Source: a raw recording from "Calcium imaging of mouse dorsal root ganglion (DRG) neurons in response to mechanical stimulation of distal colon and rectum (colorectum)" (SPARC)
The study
The authors record dorsal root ganglion (DRG) neurons, ex vivo and still connected to the distal colon and rectum, to characterise how colorectal sensory neurons respond to mechanical and chemical stimuli and in which ganglia they lie.

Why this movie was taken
It is one of many recordings made across ganglia, mice and stimuli; nobody chose it for what it shows. It films the T13 ganglion of a female mouse, 15.5 weeks, saline group. VGLUT2 sensory neurons express GCaMP6f (brighter when calcium rises); widefield. The file name suggests graded distension (steps from 15 to 60 mmHg), but this is not certain, and onset times are not recorded. Only a small share of a ganglion's neurons serve the colon. Top: fluorescence as deposited, reduced in size. Bottom: the same field, aligned, showing each spot's rise over its baseline relative to its surroundings (black none, white 4%), lightly smoothed. It hides field-wide changes; focus shifts, movement, debris or dust can also light it up. 175 frames, 0 to 34.8 s, one in 12 of 2100 kept, so brief events can be missed. The scale is not recorded, and the record's frame rate does not fit this file.

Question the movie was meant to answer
Do any neurons in this ganglion change their calcium signal during the recording, and if so which, when and for how long?

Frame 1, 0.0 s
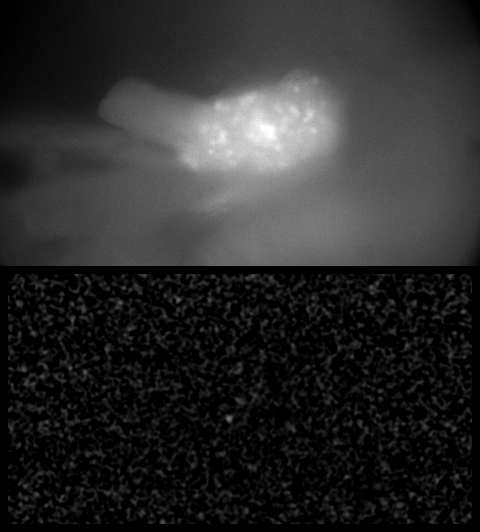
The T13 ganglion houses the cell bodies of sensory neurons whose axons run out to peripheral targets and centrally into the spinal cord. Here a stout nerve or root leaves one end of the cell-rich swelling, and the VGLUT2 neurons, mostly glutamatergic afferents, show as bright round somata over a haze from out-of-focus cells. When the colon wall is stretched, mechanosensitive endings depolarise and fire. Spikes reaching the soma open voltage-gated calcium channels, and GCaMP6f brightens, then fades over a second or so as calcium is pumped out or stored. The experiment, probably graded distension, asks which few somata are wired to the colorectum and how long they stay active.

At the start the ganglion is mostly quiet. Differences in resting brightness between somata need not mean activity, since they also reflect GCaMP expression, resting calcium and depth. Against its baseline, only one small spot stands out from the noise, in the lower part of the ganglion toward the nerve end, with a fainter patch beside it. It could be a soma with slightly raised calcium, perhaps spontaneous or left over from earlier firing, but a single weak frame cannot exclude noise or a small focus shift.

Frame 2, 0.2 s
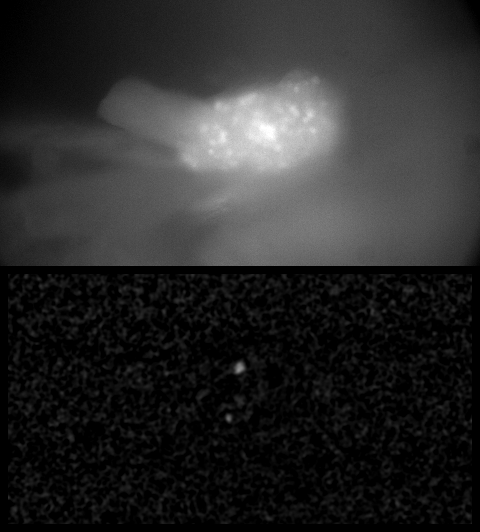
A second neuron, near the upper margin of the ganglion toward its nerve end, has probably just fired. A compact, soma-sized spot that was indistinguishable from noise in the previous frame now stands out by roughly 2% over its baseline. Such a jump within 0.2 s fits a spike or short burst invading the soma and opening voltage-gated calcium channels, since GCaMP6f rises within about a tenth of a second in other neurons. The change is small partly because haze from out-of-focus cells dilutes it. Neighbouring somata stay at baseline, as expected where sensory neurons have almost no synapses on one another, and this argues against a general focus shift.

The lower spot persists in the same place at similar strength, which makes random noise less likely than at the start, though it shows no new rise. Whether either cell answers colon stretch or fires spontaneously cannot be told without the stimulus time.

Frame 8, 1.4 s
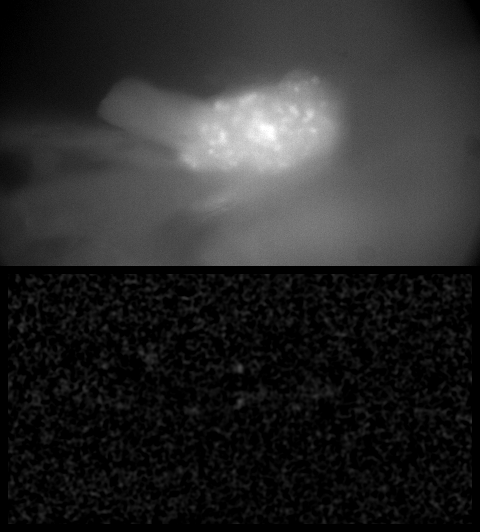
The upper neuron is clearing the calcium that entered during its brief discharge. Its signal holds near its peak until about 0.4 s, then falls steadily to about a third by 1.4 s. This fast rise and smooth decay over about a second fits one spike or short burst followed by pumping and buffering, with GCaMP6f's own unbinding adding to the delay. Sustained firing would have held the signal up, so the cell has probably fallen silent.

Two other neurons probably discharge weakly, each by about 1%. One, in the interior beyond the brightest somata and away from the nerve, is up by 0.6–0.8 s. The other, at the upper margin toward the same end, peaks near 1.0 s and is fading by 1.4 s. Separate timing suggests independent firing.

The lower spot fades smoothly into the noise by about 1.0 s, as the tail of a transient begun before recording would. A faint patch between it and the upper neuron lingers, too weak to call a response. From about 1.0 s a diffuse patch appears over the nerve trunk beside a darkened area. It is too broad to read as a soma firing, yet the tissue does not shift sideways measurably, so its cause is unclear.

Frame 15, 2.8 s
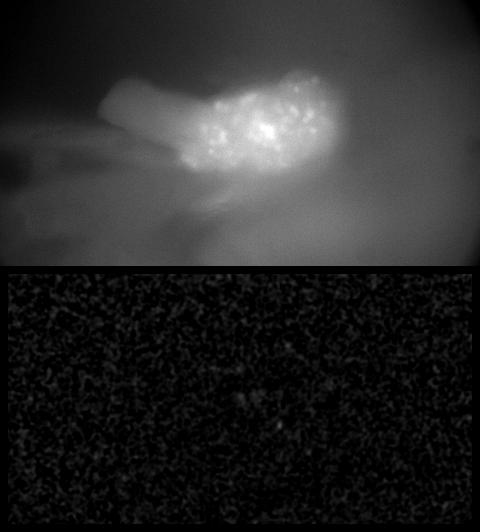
The far upper-margin neuron, away from the nerve, fires again, and a lower-margin neuron joins it. The first, last up near 1.0 s, rises between 2.0 and 2.4 s and is already fading by 2.8 s, as after a spike or very short burst. The second emerges at 2.6 s and is stronger at 2.8 s, so calcium is still high there and its duration is not yet known. Both are small, compact rises of around 1–2%. Their staggered onsets at separate sites suggest independent firing rather than one shared volley, whether spontaneous or driven by endings with different thresholds.

The neuron that fired at 0.2 s is down to about a fifth of its peak by 2.4 s, and the interior neuron is back at rest by then. The diffuse patch over the nerve trunk returns briefly at 2.4 s, again beside a darkened area. The ganglion and trunk stay still to within about a hundredth of a soma's width, so sideways movement explains neither that patch nor these spots. A faint central patch overlies the brightest somata, too diffuse to call firing.

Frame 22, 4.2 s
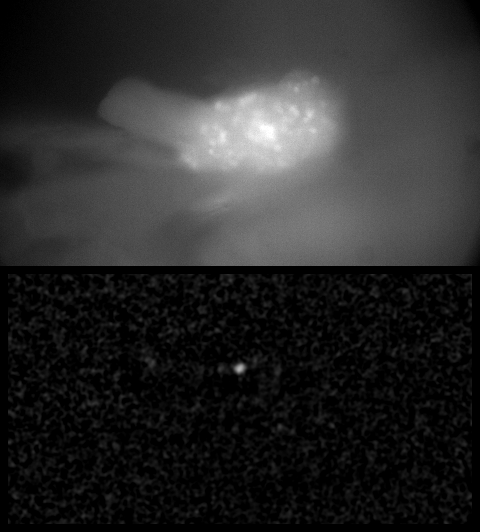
The upper-margin neuron toward the nerve end is now firing repeatedly; it is the cell that discharged at 0.2 s. Its calcium rises from 3.0 s, peaks near 3.2–3.4 s and dips by 3.6 s, then climbs again through 4.0 s to its strongest signal yet, around 3% at 4.2 s. A single spike would have decayed steadily, so fresh spikes have probably added calcium before the earlier load was cleared.

A neighbour along the same margin, farther from the nerve, gives a weaker transient, clearest at 3.4–3.6 s and down to about half by 4.2 s. The lower-margin neuron peaks near 3.2 s, drops by 3.6 s and then holds at rather more than half its peak to 4.2 s. That shelf suits a further spike, or slower clearance, better than one brief discharge.

The preparation stays still throughout, so movement does not make these peaks, and nothing here shows the attached colon being inflated. Spontaneous bursting is therefore plausible, although a stretch too gentle to move the ganglion cannot be excluded.

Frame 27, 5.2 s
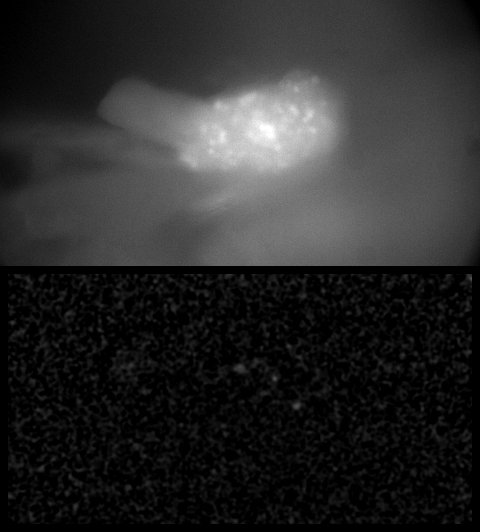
The colon has probably begun to be inflated, just as the repeatedly firing upper neuron stops. From about 4.8 s the whole preparation shifts together by roughly a twentieth of a soma's width, as a pull from the attached gut might cause. In earlier work on such preparations, distension came in 5 s steps of rising pressure [PMC6513768], but no stimulus time is recorded here. The upper neuron's signal falls through every frame from 4.2 s to roughly a third of its peak at 5.2 s, so its burst ended before the shift and the supposed step does not renew it. The decay again takes about a second, so pumping and buffering seem to be keeping up with the larger load.

The interior neuron beyond the brightest somata fires again, its compact rise of about 1% appearing at 5.0 s and strengthening by 5.2 s. This follows the shift closely, but the same cell was up at 0.8 s without one, so stretch need not be the cause. A weak soma-sized spot from 4.8 s, just deeper than the neighbour that fired at 3.4 s, may be a small transient, but the tissue shift could also produce it. There is no sign of a shared volley.

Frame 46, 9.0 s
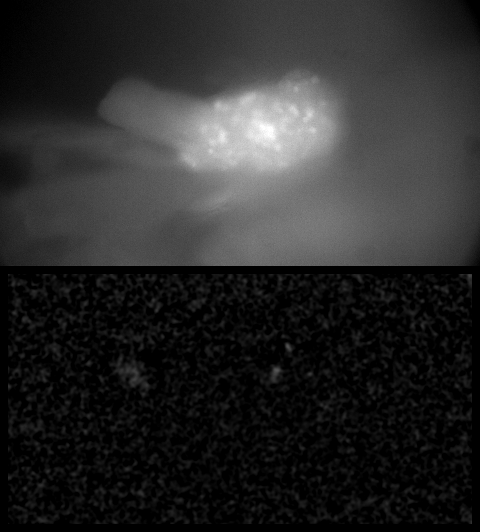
Neurons go on firing separately while the preparation is held slightly displaced, probably by a first, low pressure step. The far upper-margin neuron discharges near 5.4 and 6.6 s, clearing most of its calcium each time, and is up again at 9.0 s. It fired at a similar pace before the shift, which favours spontaneous activity. The interior neuron fades slowly, still at about a third of its peak by 7.0 s, so a few late spikes may have topped up its calcium. The upper neuron that burst near 4 s is almost cleared by 5.8 s and stays quiet, so this step does not drive it.

The weak spot seen at 5.0 s is up again at 6.4–6.6 s. A separate rise of about 1% at 9.0 s lies beside it, at the neighbour that fired near 3.4 s, so two adjacent somata are probably active at different times.

The nerve-trunk patch is bright at 7.8 and 9.0 s although the tissue holds its position, so sideways movement explains neither the patch nor these spots. A first step that recruited the colon's low-threshold afferents should add firing that lasts; none is evident here.

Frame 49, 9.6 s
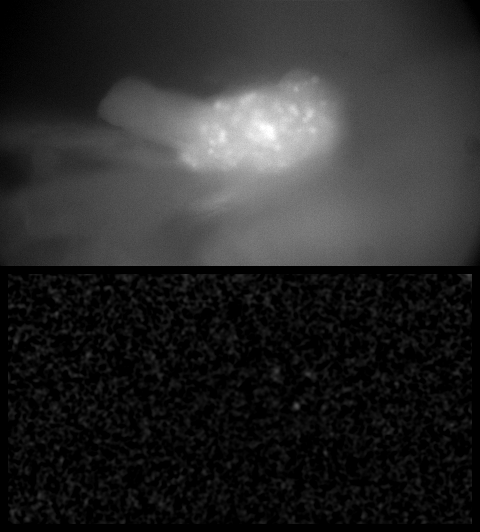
The interior neuron beyond the brightest somata has just fired again. Its compact spot is faint at 9.2 s, clear by 9.4 s and stronger, at about 1%, by 9.6 s, at the same soma that discharged around 5.0 s. The preparation holds its position while this happens, so calcium entry explains the rise better than movement.

The two cells active at 9.0 s are returning to rest. The neighbour along the upper side is down to about two thirds by 9.6 s, and the far upper-margin neuron to about a third. The latter's repeated rises at one site, with its usual decay, make real firing likely even though the nerve-trunk patch faded over the same frames.

Among the bright somata at the end away from the nerve, a faint compact spot has crept up since about 8.2 s, to nearly 1%. Slow, low-rate firing could do this, but so could drift, and it remains too weak to be sure. Activity stays sparse and staggered, without the sustained recruitment a strong stretch might cause.

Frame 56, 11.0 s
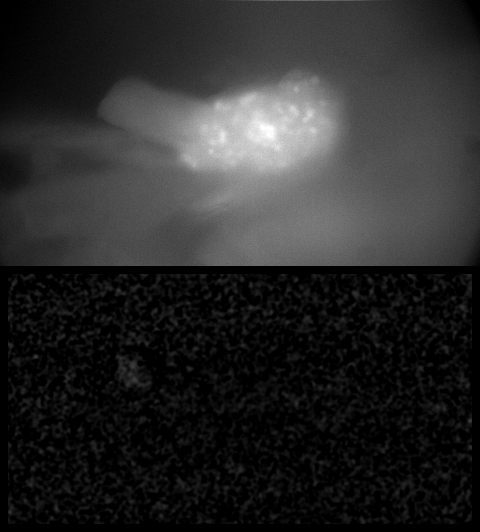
The pull on the preparation eases while its last active neurons clear their calcium. From about 9.8 s the tissue drifts roughly halfway back toward its starting position, nearly 5 s after it first moved, as if a pressure step were ending. The interior neuron peaks near 9.6 s and is still at about half by 10.4 s, so its visible rise lasts well over a second, as expected after a short burst cleared by pumping and buffering.

The faint spot among the bright somata at the far end peaks near 9.8 s, then sinks over about a second. Its slow hump differs from the sharp transients elsewhere, so a weak discharge is plausible without being certain. The neighbour along the upper side is lost by 10.0 s.

No new discharge begins from 10.0 to 11.0 s, so release of the supposed first step evokes no detectable firing. The nerve trunk brightens at 11.0 s where it had looked darkened at 9.8 and 10.6 s. That rapid reversal does not follow the slow drift of the tissue and is unlike calcium entry into axons, so something else, perhaps movement out of focus, causes it.

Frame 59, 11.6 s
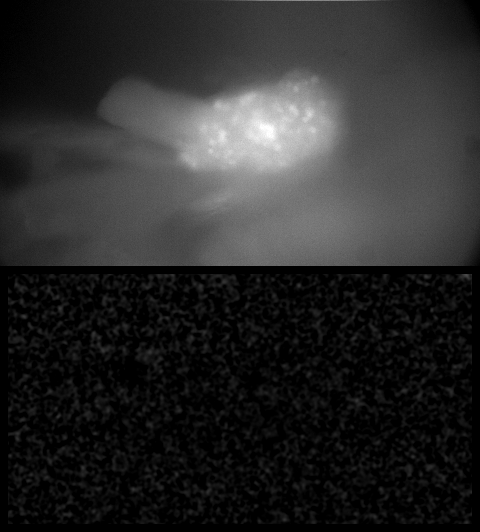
The preparation is tugged again, probably by a second and stronger pressure step, yet its neurons stay at rest. Within one frame, at 11.2 s, the ganglion and tissue around it jump by nearly a tenth of a soma's width, to a position beyond the first displacement. No clear soma-sized rise stands out from the noise between 11.0 and 11.6 s, including at the sites that fired earlier. If the colon is being stretched, its onset does not drive detectable firing in these cells, although single weak spikes or events between the kept frames could be missed.

The nerve trunk changes on its own schedule. Its broad patch holds through 11.2 s, is almost gone by 11.4 s, and leaves a slightly darkened area with a faint bright edge at 11.6 s, while the tissue stays in its new position. The somata here took about a second to clear their calcium after firing, so a loss within about 0.2 s is too abrupt for GCaMP6f reporting axonal calcium.

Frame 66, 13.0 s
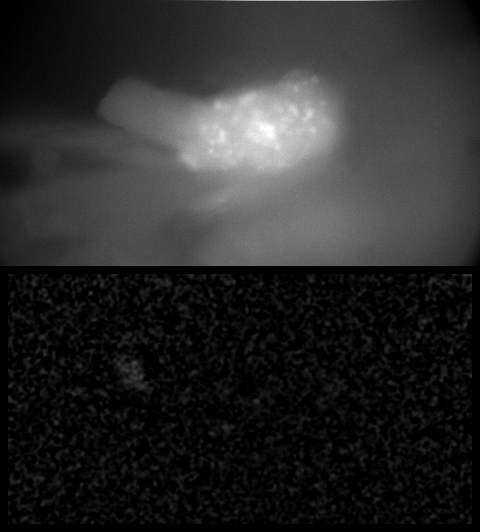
Two neurons probably give weak discharges while the preparation is held in its second displaced position. One, deep in the end away from the nerve, is up by about 1% at 11.8–12.0 s and fading by 12.2 s. The far upper-margin neuron follows at 12.2–12.4 s and is nearly back to rest by 13.0 s. Each rise is small, but it sits on one soma for two or more frames, and the far upper-margin cell has behaved this way several times already. They begin over half a second after the tissue jumped, one after the other, so nothing marks them as a common response to stretch. The other sites that fired earlier stay at baseline, and no cell holds its calcium up as a slowly adapting afferent driven by a held stretch should.

The nerve trunk goes through another cycle, darkest at 11.8 s and bright again at 13.0 s. Calcium entry into axons would not explain the paired darkening and reversal, and the tissue's sideways position does not change with it, so the source remains unknown.

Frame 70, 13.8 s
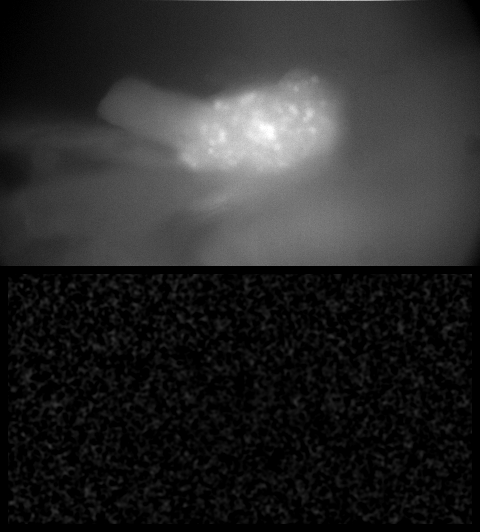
The ganglion's neurons are at rest while the preparation is still held in its second displaced position. No compact rise clearly appears and persists at any soma between 13.0 and 13.8 s, including the upper neuron that fired repeatedly around 4 s. If a pressure step is being held, these cells are either below threshold for it or do not serve the colon. The silence also fits neurons that fire only occasionally on their own, as the far upper-margin neuron seems to.

The nerve-trunk patch is strongest at 13.2 s beside a darkened area, weakens at 13.4 s and is gone by 13.6 s. A very faint patch at the ganglion's far margin, away from the nerve, is clearest at 13.2 s as well, so weak rises along the tissue edges deserve little trust as firing. The ganglion's own position does not change measurably over these frames.

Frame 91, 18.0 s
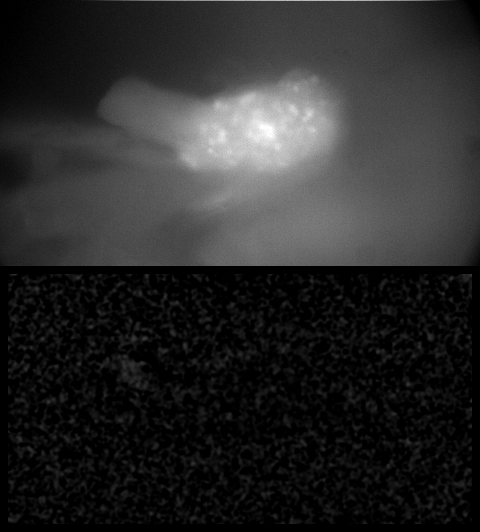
Several neurons give brief, weak discharges as the second displacement eases and a third begins. The far upper-margin neuron fires near 14.4, 15.6 and 17.2 s, most strongly at 15.6 s, keeping its irregular pace. The interior neuron beyond the brightest somata is up at 15.4–15.6 s.

The preparation drifts back from about 16.0 s, as if the second pressure step had ended after almost 5 s. During that drift, at 16.8–17.2 s, three separate somata rise within half a second: the neighbour along the upper side, the neuron deep in the far end and the far upper-margin cell. A shared trigger on release is possible, but all three have fired at other times without one, so chance overlap is as likely. All three fade through 18.0 s, as after a spike or short burst.

At 17.6–17.8 s the tissue is pulled again, farther than before, probably by a third step. No soma is clearly up by 18.0 s. The nerve-trunk patch, broad at 18.0 s, still varies without matching the tissue's position, so it does not account for these spots.

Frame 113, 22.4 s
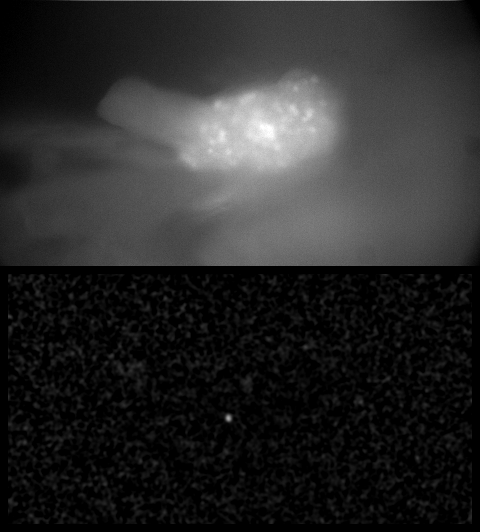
A neuron low in the ganglion, toward the nerve end, starts to fire soon after the third displacement and discharges three times while the tissue is held there. Its soma jumps by over 1% at 18.2–18.4 s, about half a second after the tissue moved, and clears most of that by 19.2 s. It then climbs through 20.2 s to nearly 4%, the strongest signal so far; a rise over 0.8 s suggests several spikes. It falls to under a fifth by 21.6 s before jumping again at 22.0–22.2 s. This is the soma whose signal was fading at 0.0 s, so it can also fire with no displacement visible.

Silence through the two smaller displacements and firing in this larger one is what a high-threshold stretch afferent might do. In pelvic-nerve ganglia such units answered 30–60 mmHg but not 15 mmHg [PMC6513768]. The rises and falls occur while the tissue holds its position, so movement does not make them.

Two other neurons fire weakly, the far upper-margin cell near 21.2 s and the neighbour along the upper side at 21.4–21.6 s, still fading at 22.4 s. A faint speck near the nerve end at 18.8 s is too brief to call.

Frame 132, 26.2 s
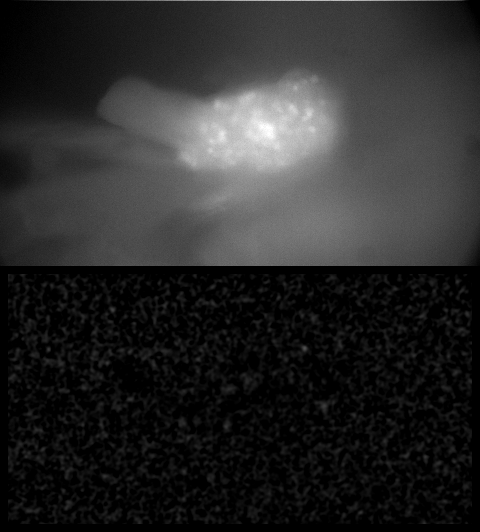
The lower neuron falls silent as the third displacement eases, then fires again just after a fourth and largest one. From 22.6 s the preparation drifts back about halfway, and the cell clears its calcium to rest by 24.0 s. At 24.2 s the tissue jumps by about a seventh of a soma's width, farther than ever. Calcium in this cell rises by 24.6 s, peaks near 24.8 s and is nearly cleared by 26.2 s. Firing that stops with release and resumes with the next pull strengthens the case for stretch, probably at the highest pressure.

Two other neurons rise in the same second: the neighbour along the upper side from 24.4 s, and one deep in the far end, strongest at 25.0 s. Both fade within about two seconds. They could be recruited by the step, but both have fired without one, so a chance overlap cannot be excluded.

A spot at the upper margin is raised too, yet it has grown and held with the tissue's displacement, so it is better read as movement at the edge. The weak interior spot just above the brightest somata persists through both pull and release; slow drift or low-rate firing could explain it.

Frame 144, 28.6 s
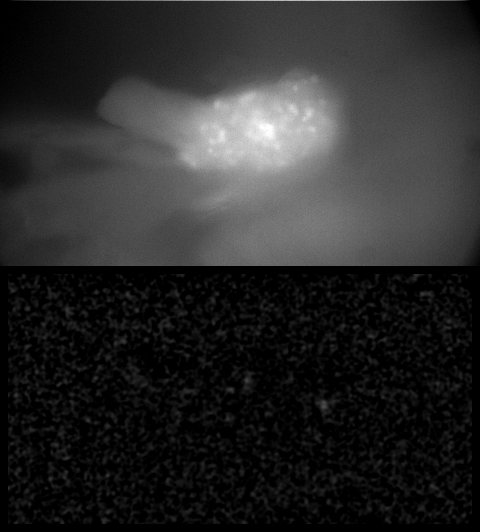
The lower neuron fires again while the largest displacement is held. Its soma is at rest at 26.8 s, jumps to a bright peak by 27.4 s, and still keeps about a quarter of that at 28.6 s, so it clears its calcium over rather more than a second. This is its second discharge in this step, after three in the one before. Peaks near 18.4, 20.2, 22.2, 24.8 and 27.4 s are 1.8–2.6 s apart, too few to establish a rhythm. Sparse firing need not argue against stretch, since pelvic colorectal afferents near threshold give only a few spikes to a stimulus lasting seconds [PMC6513768]. A contraction pulling on the ending, or the cell's own bursting, could also set the pauses.

A weak spot near the ganglion's far margin, away from the nerve, grows slowly throughout. It outlasts the usual decay, so low-rate firing during the step is possible, but creep at the displaced tissue edge is hard to exclude. The interior spot above the brightest somata flickers weakly, and the one at the upper margin is fading by 27.0 s. Recruitment has not spread.

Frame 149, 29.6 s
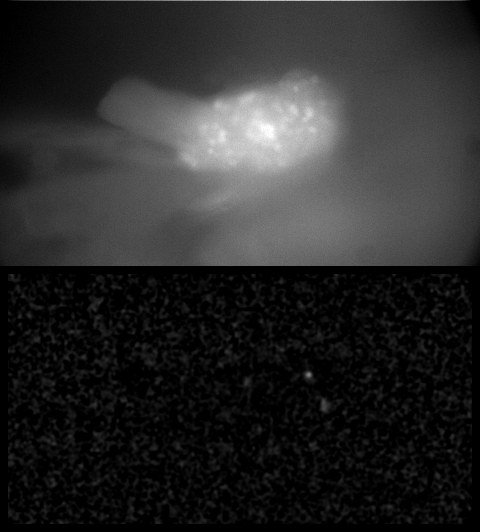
A neuron among the bright somata, at the end away from the nerve, begins firing as the largest displacement starts to ease. Its compact signal is faint at 29.0 s, clear at 29.2 s and still building at 29.6 s, to roughly 2%, which suggests several spikes adding calcium rather than one. It is the soma that gave a slow, weak hump around 9–10 s. The tissue begins to slide back at 29.2 s, yet it passed through the same positions earlier without lighting this soma, so displacement alone is a poor explanation. Firing on release, or chance timing, are both possible.

Two weaker cells precede it: the far upper-margin neuron and the interior neuron beyond the brightest somata are each up by about 1% at 28.8–29.2 s, then fade. Both fire now and then through the movie.

The weak spot by the far margin is strongest at 29.4 s. The lower neuron stays at rest, its last calcium load cleared.

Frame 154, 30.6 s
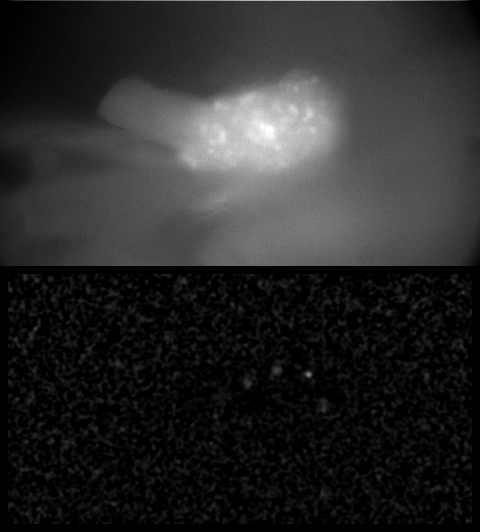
The neuron among the bright somata at the end away from the nerve is probably still firing. Its compact signal dips slightly around 30.0 s but remains near 2% at 30.6 s, over a second after it appeared. A single spike's calcium should largely have cleared by then, so further spikes have probably topped it up. The tissue slides back quickly at first and then settles while the soma stays up, which makes movement a poor explanation.

The neighbour along the upper side, between this cell and the interior spot above the brightest somata, is rising again at 30.6 s, to about 1%, as it has several times before. The interior spot persists. The far-margin spot falls to about a third by 30.0 s, as the displacement eases, then lingers faintly. It therefore followed the pull, either as low-rate firing driven by it or as an effect of the displaced edge.

The lower neuron stays silent 3.2 s after its last peak. Its pauses within the two largest displacements were shorter than this, so its silence after release fits a cell that needs strong stretch, although it could also simply have stopped.

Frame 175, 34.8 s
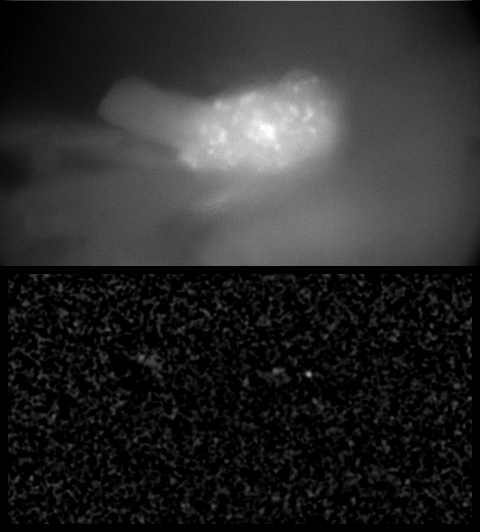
The neuron among the bright somata, away from the nerve, stays active to the end, while others still fire around it. Its compact signal weakens to about half by 32.6 s, then climbs to its highest level by 34.2 s, over five seconds after onset. Most cells here cleared within a second or two, so repeated spikes are probably sustaining its calcium, with the dip a slower spell. The tissue has settled by about 31 s without returning fully to its start, and no new pull follows, so this firing outlasts any visible stretch.

The upper neuron that burst near 4 s discharges weakly at 31.0–31.4 s. With it rise the interior neuron, peaking at 31.2 s, and the neighbour along the upper side, up from 30.6 to 31.4 s; all have faded by about 32 s. From 34.4 s the neighbour and the neuron deep in the far end are rising again, before noise increases field-wide at 34.8 s. The interior spot above the brightest somata persists weakly.

The lower neuron stays silent. A few neurons therefore change calcium, mostly briefly. The lower cell alone kept to the two largest displacements once they began; without recorded pressures or a tracer, its colonic origin remains probable at best.

